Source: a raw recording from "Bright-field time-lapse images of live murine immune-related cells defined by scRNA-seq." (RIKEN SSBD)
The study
The depositors filmed single live mouse cells in bright field, then isolated each with an automated cell picker and profiled it by single-cell RNA sequencing, which gave its type. One set covers three cell lines (T cell, leukemia, hematopoietic progenitor), the other primary blood cells (CD4+ T, CD8+ T and B cells).

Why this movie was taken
It is one of many recordings collected to pair live-cell images with sequencing-defined types, and was not chosen for any event. This cell was typed as the hematopoietic progenitor line; the three lines were imaged as a mixture (inferred from the file name). Nikon Ti2-E, 20x objective, one focal plane, 30 frames, 1 min apart, 0 to 29 min. No label or reporter: grey levels are optical contrast and depend on focus. The field is 32 x 32 µm, enlarged 4x to 0.08 µm per pixel, with fixed contrast and no averaging. The crop appears re-centred on the cell in each frame (inferred), so travel cannot be measured and surroundings may shift. Any other cell in view is of unknown type. No treatment or control is recorded; medium, temperature and substrate are unknown.

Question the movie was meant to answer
No specific question is stated; what do the cell's outline, size and internal texture look like over 29 min, and does anything change?

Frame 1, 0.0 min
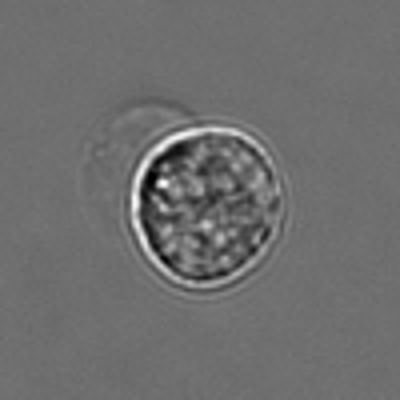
This is a single hematopoietic progenitor-line cell, a suspension-type blood precursor. Cells of this kind are usually round because a contractile actin cortex under the plasma membrane balances the pressure of the cytoplasm, and a large nucleus generally fills much of the interior. Motor transport and thermal motion normally keep mitochondria, vesicles and granules moving around the nucleus, while ion pumps hold the volume steady. With no label, contrast comes from refractive index and focus, so the movie can test whether outline, size and texture hold over 29 min, but it cannot identify organelles.

The cell is now rounded and compact, about 12 to 13 µm across, with a sharp, mostly smooth boundary and no polarised front or uropod. Its interior is coarsely granular throughout, with one especially refractile body near the edge and no distinguishable nuclear border. The boundary is weaker and slightly uneven on one flank.

On the opposite side, a faint, thin-edged dome extends about 4 µm beyond the dense body and holds only weak texture and a few specks. It could be a large, organelle-poor bleb, in which membrane has lifted off the cortex and filled with dilute cytoplasm. A thin spread lamella or the ghost of a neighbouring dead cell is also possible. Blebs accompany apoptosis, but also cytokinesis, cell rounding and the amoeboid movement of healthy leukocytes (PMC10778383), so a bleb here would not by itself mean injury.

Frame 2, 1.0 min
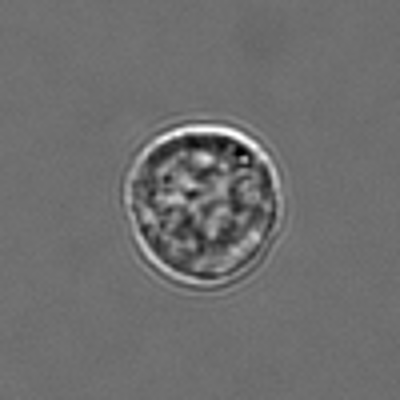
The progenitor keeps its round, compact shape and its size, still about 12 µm across, which suggests that volume control and cortical tension are holding. The faint dome has disappeared within a minute, leaving no scar or fragment beside the cell. A large bleb can be pulled back on this timescale as actin and myosin reassemble beneath its membrane, but the body shows no measurable gain in size from returned fluid. The dome may instead have been a ghost or thin neighbour that drifted off or was left behind as the crop followed the cell, or it may now lie above or below the body. Its loss weakens the case for lasting injury.

The granular interior is thoroughly rearranged. A refractile body sits near a different edge, roughly a quarter-turn away, and the brighter rim and dark subcortical crescent have shifted the same way. Rolling of a loosely attached cell probably explains much of this. Motor transport could also contribute, and one-minute sampling cannot confirm that this is the same body.

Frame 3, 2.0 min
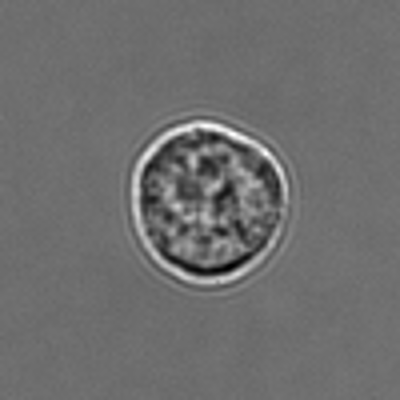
The progenitor holds its volume, still about 12 to 13 µm across, but its cortex is no longer evenly rounded. One flank has flattened into a shallow dip beside a blunt corner, near where the refractile body lay a minute ago. Local actomyosin contraction or a weak membrane protrusion at the corner could produce this within a minute, and so could a cell that was already uneven turning a new side into profile. No bleb or polarised front is visible, and the dome has not returned, so nothing here points to ongoing injury.

The refractile body is no longer visible, and the granules cannot be matched by turning the earlier pattern in the plane. The cell has probably tumbled, carrying that body out of focus, while organelles also moved. A smooth, dark crescent now lines the side roughly opposite the flattened flank. It may be a granule-poor layer under the membrane, although edge optics could deepen it.

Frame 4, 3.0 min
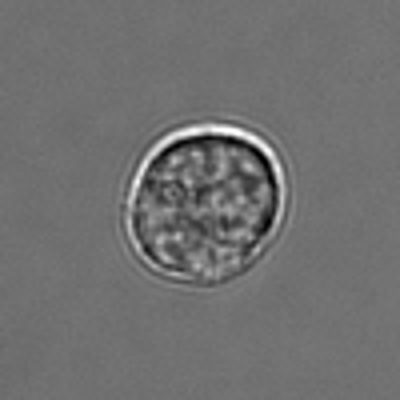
The progenitor has rounded out the flank that was dipped a minute ago while keeping its size, about 12 to 13 µm across. Its volume and cortical tension therefore seem to hold even as its outline changes. The dip and corner may have relaxed as cortical actomyosin evened out, or the cell may have turned them out of profile.

Turning fits the wider change better. The dark, granule-poor crescent has passed from one side of the cell to nearly the opposite side and now spans a longer arc. Across from it, the edge is slightly flattened and its rim is faint, with granules reaching almost to the boundary. The crescent and the flatter flank thus remain roughly opposite, as if an asymmetric cell had rolled, although the granules cannot be matched to confirm it. A change in tilt or focus could also move the crescent and weaken the rim, so the faint edge is not evidence of a membrane break. No bleb or leading edge is visible.

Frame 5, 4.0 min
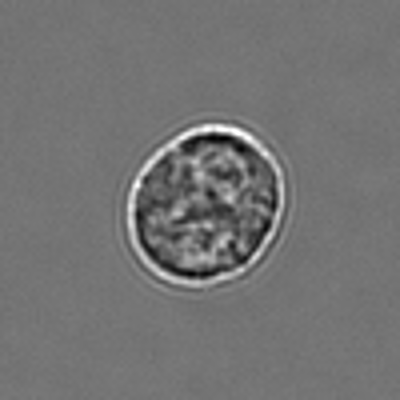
The progenitor keeps its cortex and membrane sealed. The flank with the faint rim a minute ago now has a continuous, sharp boundary, which supports reading that weak edge as tilt or focus rather than a break. The cell is still about 12 to 13 µm across, so it shows no sign of swelling or shrinkage.

Its outline has become slightly oval, with two gently flattened flanks facing each other across the short axis. Uneven cortical tension could produce this within a minute, as could an already oval cell rolling into a new view. No bleb or leading edge is visible.

The dark margin is now split into arcs near opposite ends of the cell, one of them where granules reached the edge before. This weakens my earlier use of a crescent paired with a flatter flank to track rolling; the margin probably depends partly on tilt and focus. The granules are again rearranged beyond matching, so tumbling and organelle movement cannot be separated.

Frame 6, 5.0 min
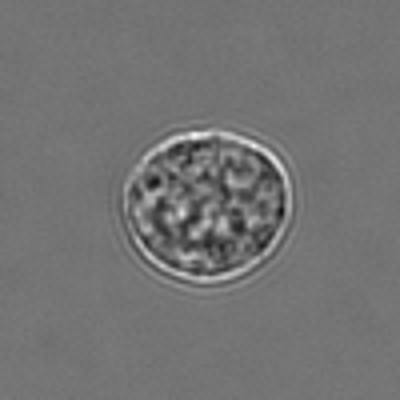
The progenitor keeps its volume while becoming more clearly oval, about 13.4 by 12 µm, with its long axis in a new direction. The projected area has barely changed, so this looks like redistribution of shape rather than swelling. Cortical actomyosin may be tightening unevenly, or an already oval cell may have rolled again.

At one end of the long axis the boundary has thinned into a faint, slightly bulging edge, with a second weak line just inside it. This could be a shallow lift of membrane from the cortex, far smaller than the initial dome, but a tilted edge leaving focus would look similar. The boundary appears continuous, with no sign of leakage.

The dark margin has mostly broken up and the rim is weaker, supporting the view that the margin depends on tilt and focus. Granules now appear as discrete spots, including a compact dark body near the faint end. It may be a vesicle or dense granule, but cannot be linked to the earlier refractile body.

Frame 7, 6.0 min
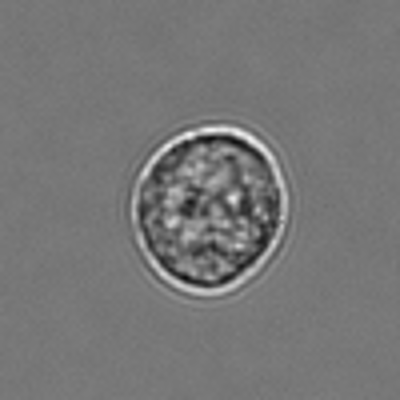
The progenitor has kept its volume and oval form, but its long axis now lies about a quarter-turn from where it was, at roughly 13.5 by 12.5 µm. An oval cell rolling to a new orientation would do this while leaving its proportions nearly unchanged. Cortical actomyosin relaxing along one axis and tightening along the other could also reshape it within a minute. Simple turning in the plane is unlikely, because the granules do not match and both ends of the new long axis have strong, sharp rims.

The faint, doubled edge has become a single continuous boundary, so it was either a shallow membrane lift that resealed to the cortex or, more likely, a tilted edge. One flank is now flattened between two blunt corners, with no bleb or leading edge.

The dark margin has returned along much of the periphery as the rim strengthened, again suggesting dependence on tilt and focus. The compact dark body is gone from its former site; dark spots nearer the centre cannot be linked to it.

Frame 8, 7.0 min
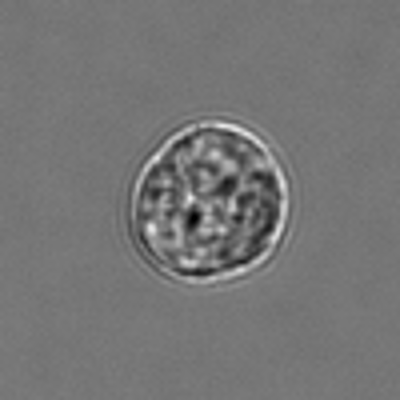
The progenitor is still adjusting its outline without a clear change in volume. It has become more compact, at roughly 13 by 12.4 µm, and the slightly smaller profile is within what a thinner, refocused rim could cause. The flattened flank persists at a shallower angle, and a second flank opposite now has a faint dip. Local cortical contraction could produce that dip within a minute, but so could rolling of an uneven cell. The boundary remains closed, with a weak doubled line along one lower flank but no bleb or leading edge.

Inside, the fine granules have given way to fewer, coarser spots, including a very dark compact body about 1 µm from a dark spot seen a minute ago. It may be the same organelle brought into focus, though neighbouring granules do not match. As at 5 min, discrete spots accompany a weaker rim, so the coarser texture probably reflects a different focal level through the cell rather than organelles clustering.

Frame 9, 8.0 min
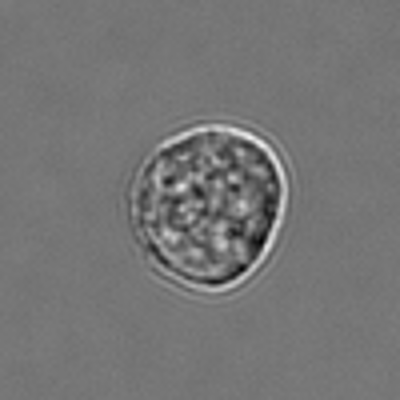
The progenitor has drawn one end into a blunter, narrower taper, giving it an egg-like outline of about 13.4 by 12.4 µm with little change in projected area. Volume therefore still seems to be held while the shape shifts. The two flanks leading to that end have straightened, which could reflect cortical actomyosin tightening along the sides. Rolling of an already uneven cell would look similar, and the taper alone does not establish a uropod or polarity.

One side flank now has a faint outer boundary with a weak line roughly 1 to 2 µm inside it, extending the doubled edge seen a minute ago. Some granular texture lies between the lines, which favours a sloping edge over a fluid-filled bleb, though a shallow membrane lift remains possible.

The very dark body is no longer recognisable and fine granules have returned. Such a quick reversal supports a change of focal level or tumbling, rather than lasting organelle clustering. The dark margin is strong again beside the tapered end.

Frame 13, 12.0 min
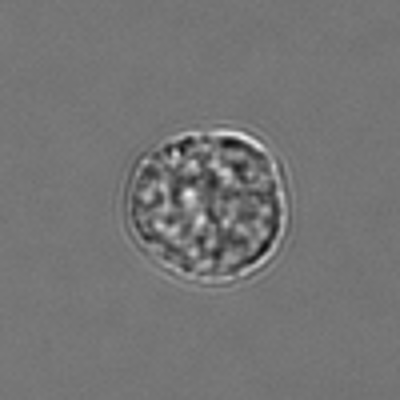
The progenitor kept changing outline for three minutes, then rounded up. By 9 min it had elongated to about 13.4 by 11.6 µm; at 10 and 11 min it was angular, with straight flanks, blunt corners and a shallow dip. It is now about 12.4 by 12.1 µm. A rigid egg-shaped cell rolling would hardly give such varied corners, so cortical actomyosin is probably also tightening and relaxing locally, although rolling of an irregular cell remains possible. The taper did not persist as a stable uropod. Its profile is slightly smaller than at 8 min, but the present view may be nearly end-on and the rim is thinner, so volume loss is not shown.

The doubled flank persisted at 9 min and became one sharp boundary by 10 min, favouring a tilted edge over lasting membrane detachment. Very dark granules appeared near different edges from minute to minute, and lie beside another edge now. Rolling could carry one cluster around, but several clusters passing through focus would look alike.

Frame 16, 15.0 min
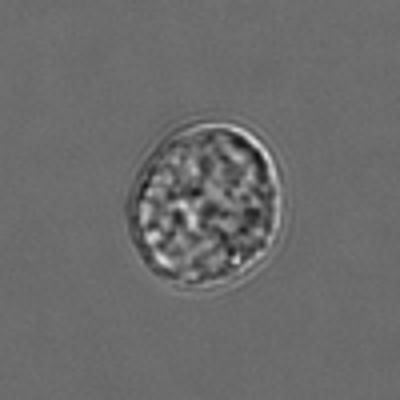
The progenitor went through another cycle of rounding and elongation while keeping its volume. At 13 min it had a blunt corner on one flank, with very dark granules reaching almost to the edge; by 14 min it was smooth and nearly circular, about 12.5 by 12.2 µm. It is now oval, roughly 13.2 by 11.7 µm. The projected area hardly differs from that at 12 min, so the smaller profile then was not the start of progressive shrinkage. A corner that disappears within a minute could reflect local actomyosin tension evening out, but rolling of an uneven cell remains equally possible.

At 13 min a curved dark line crossed part of the interior, then was lost within a minute. It may have been a nuclear border or fold passing through focus, and is too brief to suggest division. One flank now has a soft, sloping edge opposite a sharp rim, probably from tilt. No bleb or stable front has formed.

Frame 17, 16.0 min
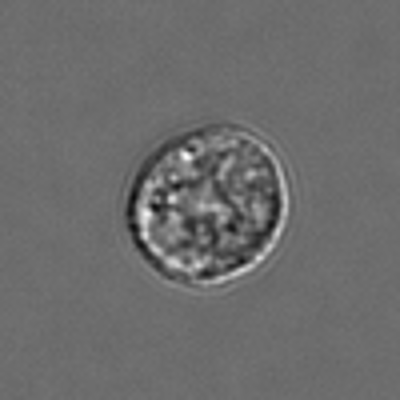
The progenitor has rounded up again, from about 13.2 by 11.7 µm to roughly 13 by 12.5 µm, with one flank still slightly flattened. The modest gain in profile is within what a turning oval cell and a thicker, refocused rim could produce, so swelling is not shown. Cortical tension evening out would also round the cell within a minute.

The soft flank now has a continuous, broad dark margin, while the opposite rim stays bright, which supports tilt or focus over membrane detachment. A small, highly refractile body with a dark partner lies just inside the flattened flank, nearly opposite the bright granule seen near the edge a minute ago. Tumbling could have carried one body across, but a second vesicle or dense granule entering focus is as likely.

A curved dark line again crosses part of the interior, somewhat like the one at 13 min. It adds little support for a nuclear fold or lobe border, because granules formed dark alignments of similar strength at 1 and 4 min. No bleb, furrow or leading edge is visible.

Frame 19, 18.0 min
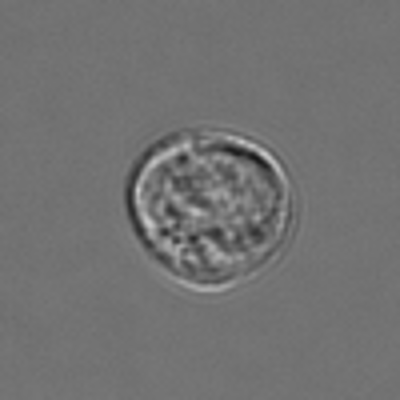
The progenitor has become angular and then rounded again while holding its volume, now about 13 by 12.6 µm. At 17 min it had straight flanks and blunt corners, and one side had a broken, faint rim with a weak outer line. That side is now a closed, smooth boundary. Local cortical tension easing could explain this, as could an uneven cell rolling, and the quick recovery argues against a membrane break. The small notch where the rim's contrast reverses is probably a change in edge tilt, not a furrow.

The interior now looks more ordered. Dark granules form a loose band across one side, leaving a broad, finely textured zone over much of the rest. That zone may be an eccentric nucleus with organelles crowded beside it, although no nuclear border is resolved and a different focal level could give the same pattern. The refractile body was already gone at 17 min, and the curved line seen at 16 min cannot be followed, so its reading as a nuclear fold remains unsupported.

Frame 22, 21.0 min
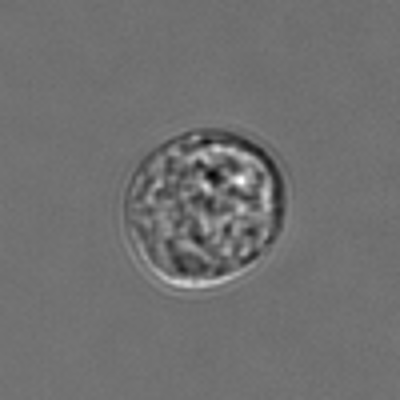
The progenitor again reshaped and recovered without a sustained size change. At 19 min it was elongated to about 13.3 by 12.4 µm, with a smooth, granule-poor cap bulging slightly between two shallow shoulders. Cortical tension squeezing the sides, or a local weakening of the cortex, could push out such a cap, but an uneven cell rolling into profile could look the same. The cap was gone by 20 min, when another flank had straightened. The cell is now nearly round, about 12.6 µm across, with one flank slightly flattened and no stable front.

The ordered interior seen at 18 min did not last, so it gives little support for a nucleus held to one side. A refractile body near the edge at 20 min has no counterpart there now, while a similar one lies about 6 µm away beside a very dark granule. Rolling could carry it that far, as could motor transport, but it may be a different body. A smooth, line-bordered patch near the former cap could be a vacuole or a nuclear lobe.

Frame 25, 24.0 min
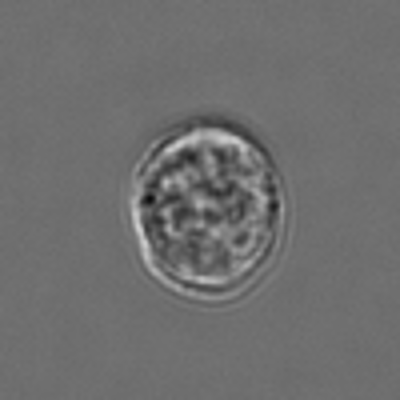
The progenitor has gone from nearly round to its most elongated shape so far without clear evidence of swelling. At 22 min it was about 12.5 µm across, with a broad dark margin along one side and a bright line just inside it. By 23 min it was angular with straight flanks, and it is now roughly 13.8 by 12 µm. Tightening of cortical actomyosin around the middle could squeeze it longer, but an irregular cell rolling into side view would look similar, and the thicker rim inflates the long axis.

Both ends now have a doubled boundary about 1 µm deep with few granules, and one outer line begins at a small shoulder. Much of this doubling is probably optical: the margin at 22 min had nearly the same spacing of about 1.1 µm, on a cell whose rim has been reversing contrast as its edge passed through focus. A shallow membrane lift at the shoulder, or an organelle-poor cortical layer, remains possible. Dark granules sit under opposite flanks, but no furrow joins them, so division is not indicated.

The smooth patch seen at 21 min was lost by 22 min, weakening its reading as a vacuole or nuclear lobe. A small ring-like body near one edge may be a vesicle.

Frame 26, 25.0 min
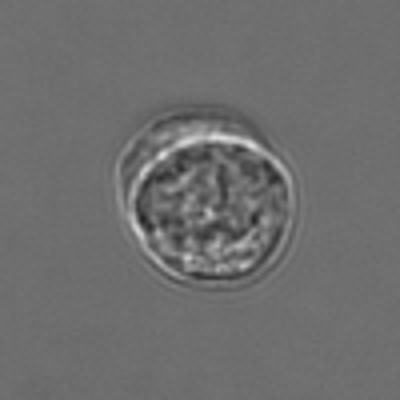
The progenitor has probably pushed out a broad, shallow bleb: over about a third of its perimeter, a thin membrane now stands up to roughly 2 to 2.5 µm beyond the dense body. If the membrane peeled from a weakened cortex, cytoplasmic pressure could fill the space well within a minute; bleb expansion elsewhere takes roughly 10 to 30 s (PMC4632591). The dome lies on the side where the doubled boundary and small shoulder lay at 24 min. That boundary may have been an early membrane lift, but it is a weak precursor, because a similar dark margin already bordered part of that side at 22 min. The dome holds few granules but some faint texture, suggesting dilute cytoplasm rather than pure fluid. A thin lamella, or a standing cap rolled into profile, remains possible.

Beneath it, the dense body keeps a sharp, continuous rim at about 13.2 by 12.1 µm, so the cell shows no collapse or obvious leakage. The dome recalls the one at 0 min, which makes a ghost or neighbouring cell somewhat less likely there, although the first dome was fainter and reached nearly twice as far. The ring-like body is no longer recognisable, and granules are again rearranged, by tumbling, organelle movement or a new focal level.

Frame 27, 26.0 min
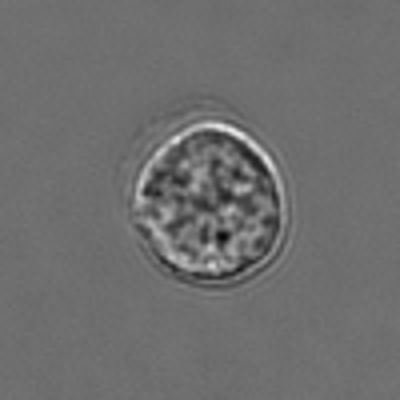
The progenitor's dome has faded strongly but has not quite gone. Over about a quarter of the perimeter, on the flank where it stood a minute ago, a faint, textured outer edge still lies roughly 2 to 2.5 µm beyond the dense body, with about a third of its earlier contrast. In other cells, a reformed cortex pulls a bleb back over about one to two minutes (PMC4632591), and the fading could belong to that. A simply retracting bleb should also become shallower, however, and this remnant has hardly lost height. Its membrane may instead have tilted or moved out of focus, or its contents become more dilute, so retraction is not yet shown.

The dome has kept to much the same flank while the granules inside have rearranged beyond matching. That argues against a complete tumble in this minute, and leaves more room for organelle movement and a change of focal level. The dense body is now about 12.8 by 12 µm, with no gain in profile from returned fluid, although a shallow dome might add too little to measure.

The side under the dome is a closed, strong rim rising to a blunt apex, with no sign of rupture. On an adjacent flank, a small notch marks where rim contrast reverses, probably a tilt change like that at 18 min.

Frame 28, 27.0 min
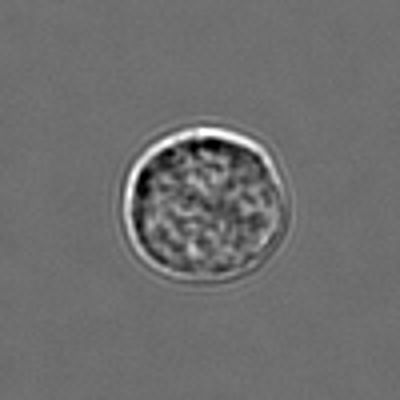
The progenitor has eased out of its pointed outline into a smoother, broader one without a clear change in volume, now about 12.9 by 12.3 µm. The small gain in profile is within what a thicker rim could add. Cortical actomyosin tension evening out would flatten the apex within a minute, and so would an uneven cell rolling.

The faint outer edge that remained of the dome is now gone, so the dome took up to two minutes to disappear. That fits the pace of a retracting bleb, but a cap turned out of view or out of focus is not excluded.

The notched flank now has a strong, closed rim, so the notch was not a lasting constriction. The weak, contrast-reversed edge now lies on roughly the opposite side, beside a blunt corner, which again suggests tilt rather than damage. Very dark patches line the strong rim, and may be granules under the cortex deepened by edge optics. The dark granule seen off centre is no longer recognisable, and the interior is finer-grained, consistent with tumbling or a new focal level.

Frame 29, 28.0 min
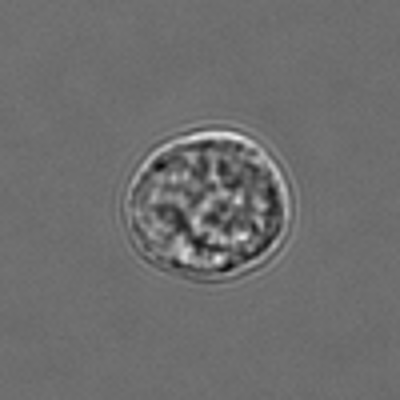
The progenitor has settled into a smooth, slightly flattened oval, about 13 by 11.9 µm, while holding its volume; the small loss of profile is within what its thinner rim could cause. Uneven cortical tension or an oval cell rolling could both do this. The weak edge and blunt corner are now a closed, rounded boundary, again arguing against membrane damage. The opposite lower flank has a faint doubled line, probably a sloping edge, and no dome has returned.

Inside, a dark curved band about 6 to 7 µm long now sets off a paler zone beside that flank, with two refractile bodies between the band and the edge. It is a clearer version of the lines at 13 and 16 min, so a nuclear fold or lobe border regains some support, although aligned granules could mimic it. No furrow indents the outline where the band nears it, so division is not indicated. The coarser texture and thinner rim suggest a new focal level or tumbling, rather than organelles clustering.

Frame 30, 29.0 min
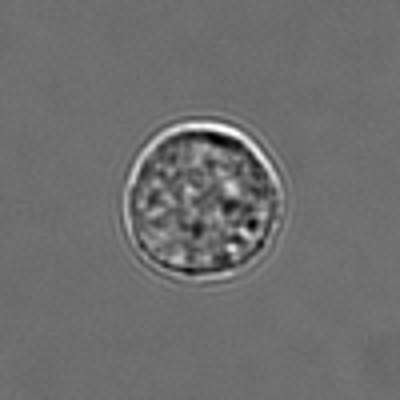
The progenitor ends the recording rounded again, at about 12.6 by 12.5 µm, with nearly the same projected area as a minute ago, so it is still holding its volume. Cortical actomyosin tension evening out could round the oval this quickly, as could an oval cell rolling toward an end-on view. One flank remains straight and leads to a blunt corner where the rim fades, probably through tilt.

The dark curved band is gone within a minute, so the support I gave a nuclear fold at 28 min was too strong; briefly aligned granules or a passing focal level explain it as well. Very dark granules and two refractile bodies now cluster beneath the weaker flank, but cannot be matched to the earlier pair.

Over 29 min, the cell repeatedly changed outline and texture without sustained swelling, shrinkage, polarity or division. The dome at 25 min, still faintly present at 26 min, suggests occasional blebbing without lasting injury, and the one at 0 min may be another case. Tumbling, focus and active reshaping cannot be fully separated.

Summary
This hematopoietic progenitor-line cell behaved as a rounded, non-polarised suspension cell. In such cells, ion pumps generally set the volume, while a contractile actin cortex resists internal pressure and rounds the surface. Here the dense body stayed near 12 to 13 µm across, and its projected area varied by only about 4% without a sustained rise or fall beyond what rim focus explains, so volume was probably held. Its outline kept changing: oval at 5 min, angular at 10 to 11 min, nearly circular at 14 min, oval at 15 min, elongated at 24 min (about 13.8 by 12 µm) and round at 29 min. Local tightening and relaxing of the cortex, rolling of an uneven cell, or both could produce this. A thin-edged dome stood about 4 µm beyond the body at 0 min and was gone by 1 min. Another stood about 2 µm out at 25 min, persisted as a faint outer edge at 26 min and was gone by 27 min, much as a retracting bleb might be. Granules and refractile bodies rearranged beyond matching in every minute, through some mix of tumbling, organelle motion and focus.

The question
The movie answers this partly. It clearly shows a compact, granular cell with a mostly sharp boundary and roughly constant size (0, 5, 15 and 29 min). Outline and texture do change from minute to minute: the cell alternates between round, oval and angular, and domes appear at 0 and 25 min. I saw no division, stable front, uropod, lasting swelling or shrinkage, or obvious rupture. The movie does not show why the shape changes. One focal plane, one-minute sampling and re-centring leave active reshaping, rolling and focus entangled. The cell's edge also passed slowly through focus: its rim contrast weakened, reversed along much of the edge by about 22 min, and recovered by 27 min. Doubled edges and dark margins in that period are therefore weak evidence about the membrane. True volume and the nucleus are unresolved.

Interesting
1. The cell may bleb occasionally. A dome at 25 min remained as a faint edge of similar height at 26 min and was lost by 27 min, which could mean local cortex weakening followed by repair, although the lack of shrinkage before it vanished leaves tilt or focus possible. The doubled boundary at 24 min is a weak precursor, since a similar margin was present at 22 min. Another cell of this line, filmed the same way, showed a small dome that was also gone a minute later. Confidence is moderate for 25 min and low for 0 min, where a ghost or neighbour is possible. Membrane and F-actin labels, imaged every few seconds in three dimensions with and without blebbistatin, would test it.

2. The cell may reshape its cortex without polarising, since its corners and flattened flanks vary more than rolling of a rigid egg-shaped body would easily give. The dome also kept to much the same flank from 25 to 26 min while granules rearranged, so full tumbling is unlikely to explain every change. Confidence is low to moderate. Volumetric imaging of a gently immobilised cell, with a nuclear marker to report rotation, would separate the two.

3. Curved dark lines crossed the interior at 13, 16 and 28 min, perhaps marking a folded or lobed nucleus. Confidence is very low: only the 28 min band stands out, similar dark alignments occur in other frames, and each vanished within a minute. A live DNA dye or lamin reporter with z-stacks would decide.

